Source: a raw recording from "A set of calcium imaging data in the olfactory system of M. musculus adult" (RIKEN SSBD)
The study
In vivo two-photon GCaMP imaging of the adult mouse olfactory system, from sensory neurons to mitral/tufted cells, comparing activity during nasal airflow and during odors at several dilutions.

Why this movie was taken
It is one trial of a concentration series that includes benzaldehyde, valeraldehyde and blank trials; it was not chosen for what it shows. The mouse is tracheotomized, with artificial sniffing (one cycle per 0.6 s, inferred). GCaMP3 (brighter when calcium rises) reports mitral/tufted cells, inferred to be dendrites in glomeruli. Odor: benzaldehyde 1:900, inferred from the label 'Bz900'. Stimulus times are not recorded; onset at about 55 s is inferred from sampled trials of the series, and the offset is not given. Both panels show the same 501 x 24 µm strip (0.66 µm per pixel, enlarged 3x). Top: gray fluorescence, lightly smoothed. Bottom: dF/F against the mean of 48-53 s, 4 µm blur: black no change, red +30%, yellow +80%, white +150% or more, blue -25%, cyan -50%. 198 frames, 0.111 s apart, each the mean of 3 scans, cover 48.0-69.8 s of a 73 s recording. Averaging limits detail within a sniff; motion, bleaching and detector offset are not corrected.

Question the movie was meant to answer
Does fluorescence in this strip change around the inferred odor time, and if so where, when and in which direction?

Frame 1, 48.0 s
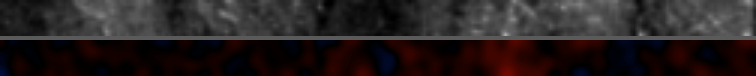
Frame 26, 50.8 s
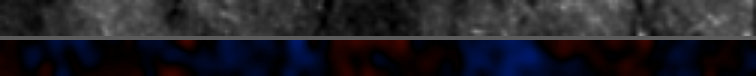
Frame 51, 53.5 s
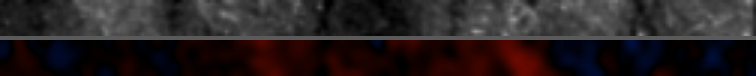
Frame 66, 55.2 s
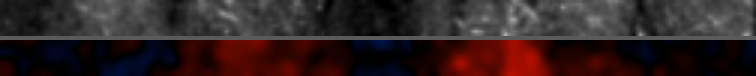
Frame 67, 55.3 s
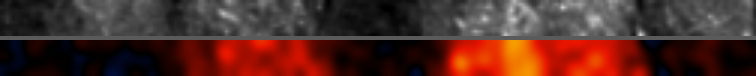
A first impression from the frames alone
A persistent sub-band of the inner glomerulus swings most in every phase. Seen: the same band shows the larger rise at 55.3 s, the brightest plateau, the first and deepest dip (alone below rest at 62.2 s) and the strongest late pulses (68.5-69.8 s). The side toward the gap shares the plateau but dips only about 8% and pulses less. The band's inner edge recurs at nearly the same place. Inference: tufts of different cells (for example external tufted and mitral) or two glomerular compartments may share odor drive but differ in airflow drive and after-suppression. It could also be a third, small glomerulus, or a band with less non-responsive background fluorescence.

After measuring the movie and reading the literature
One edge of a glomerulus pulses more
In one glomerulus of one mouse, a strip along one edge pulsed more with each artificial sniff in all five recordings and fell further below rest after odor in all four odor recordings, but why is untested.

The tests that would settle the cause (z-stack, axon marker, sparse labeling) cannot be run here, and a new test by response level went against two separate drives. What stays is descriptive, from one glomerulus in one mouse.

A glomerulus is usually read as one channel, though its mitral and tufted cells are known to differ. The strip along one edge is real. In the main trial it rises more at onset (+107% against +76%), dips deeper (-38% against -18%) and pulses more late (+41% against +23%). Across movies it pulses more at rest in 5 of 5 and dips deeper in 4 of 4 odor trials, weakly in valeraldehyde 1:300. 'Every phase' fails: the plateau is nearly equal, the larger rise is missing in valeraldehyde 1:300, and benzaldehyde 1:100 has no late pulses.

A sniff map made from the blank alone, not using the strip as reference, correlates with the dip in 4 of 4 odor trials (r=-0.69 to -0.34), beyond shifted maps. Most of this is a contrast between two zones; inside the gap side it is absent in both valeraldehyde trials. The dip is also deeper in the strip when expressed in units of its own pulsing, so pulsing size alone does not set it. Neighbouring glomeruli do not show a comparable link.

Constant background cannot change fluctuation slopes. The strip/gap-side slope falls during odor in 2 of 4 odor trials (1.49 to 1.05 and 1.27 to 0.99), not in the blank, and not clearly in the other two. A fixed scale is thus refuted in two trials. But the slope stays near rest at low odor level and falls at high level, as unequal indicator saturation would give. I lowered the novel reading to 20%.

Could processing produce it? Drift is at most 0.3 µm and clipping was avoided by pixel choice. Averaging three scans reduces sniff amplitude but equally at both places, and blur can only soften the border. One thin plane cannot exclude out-of-focus light, which may exaggerate the dip difference, or a third glomerulus, unlikely given similar odor ratios and timing. The 22 s excerpt and 5 s baseline limit the late phase.

Nearest known: sister tufted cells of one glomerulus differ in inhalation-linked responses (PMC6597857). Left as new is a tuft region fixed in place across trials. The likely source, Iwata et al. 2017, could not be opened. Seen: place, pulsing, dip. Untested: airflow as cause, loss of drive, cell type.

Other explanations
1. Shared drive with unequal indicator saturation (about 30% as the reason the scale changes). Test run: the slope stays near rest at low odor level (Var300 1.56 vs rest 1.61; Bz100 1.13-1.22 vs 1.22) and falls at high level (Var100 1.20, then 0.99; Bz900 0.96; Bz100 1.03), as saturation predicts. A monotone map cuts the residual from 20.7 to 10.9 (Bz900) and 17.5 to 6.5 (Bz100). It still needs different calcium or indicator states in the two places.

2. Static background dilution alone (about 10%). Constants drop out of raw slopes, which change in 2 of 4 odor trials. It may contribute.

3. Slow added fluorescence filling the gap side's dip (contributor; about 10% as the whole). Needs 13-18% of F0 in the valeraldehyde trials but 34% (Bz900) and 83% (Bz100). A spot in the gap side brightens in Bz100. It cannot make the resting pulsing difference.

4. Separate small glomerulus (about 5-10%). Plateau ratios 0.97, 1.10, 1.19, 1.33 and lags of -1 to 10 ms argue against it; a strip 24 µm high cannot exclude it.

5. Drift, clipping or bleed: drift at most 0.3 µm; clipping excluded by pixel choice. The neighbour is above rest after odor in all four odor trials, so its bleed would shrink the band's dip.

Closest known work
Nearest: PMC6597857 (opened, passages). Sister tufted cells of one mouse glomerulus differ in inhalation-linked responses under artificial inhalation. Same: diversity inside one glomerulus. Left as new: a region of the tuft, fixed in place over five trials, with stronger resting pulsing and a deeper dip after odor.

PMC5890244 (opened, passages): sister M/T cells of the M72 glomerulus respond diversely to most ligands but alike at first to the strongest. Differs: spikes, awake mice.

PMC8270923 (opened, passages): two sensitivity profiles within single glomeruli. Differs: Xenopus larvae, sensory axons.

PMC8059884 (opened, passages): M/T suppression nearly always accompanied by glutamate suppression; inhalation coupling falls at higher concentration. Differs: per-glomerulus traces.

PMC13116878 (opened, passages): basal activity differs between glomeruli, partly airflow-driven. Differs: between glomeruli.

PMC7378796 (opened, passages): sniff-locking of sensory and projection neurons. Differs: single cells.

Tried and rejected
- k-means on pixel waveforms: in Bz900 it isolated only outer edge columns, so no support for two sharp compartments; the first component holds 96-98% of variance in the three strong trials.
- First blank map used the band's own trace as reference (r=-0.75, -0.62, -0.40, -0.35); replaced by an unreferenced one, slightly weaker.
- Map in control glomeruli: left 0.18, -0.20, 0.16, 0.02; outer -0.28, -0.25, -0.26, -0.18. No rule for glomeruli in general follows.
- Band/gap-side lag: -1 to 10 ms, no phase difference.
- Dip ratio as proof of two signals: rejected, slow light can mimic it.
- Matched-gap-side test of a static map: fails in Bz100 (band lower by 0.24 F0), not in Bz900 (+0.03), Var100 (-0.02) or Var300 (-0.04).
- Halves of other glomeruli also change slope in places (left in Bz100, 1.13 to 1.32; outer in Var300, 1.11 at rest, 1.73 late), so some inhomogeneity is general.

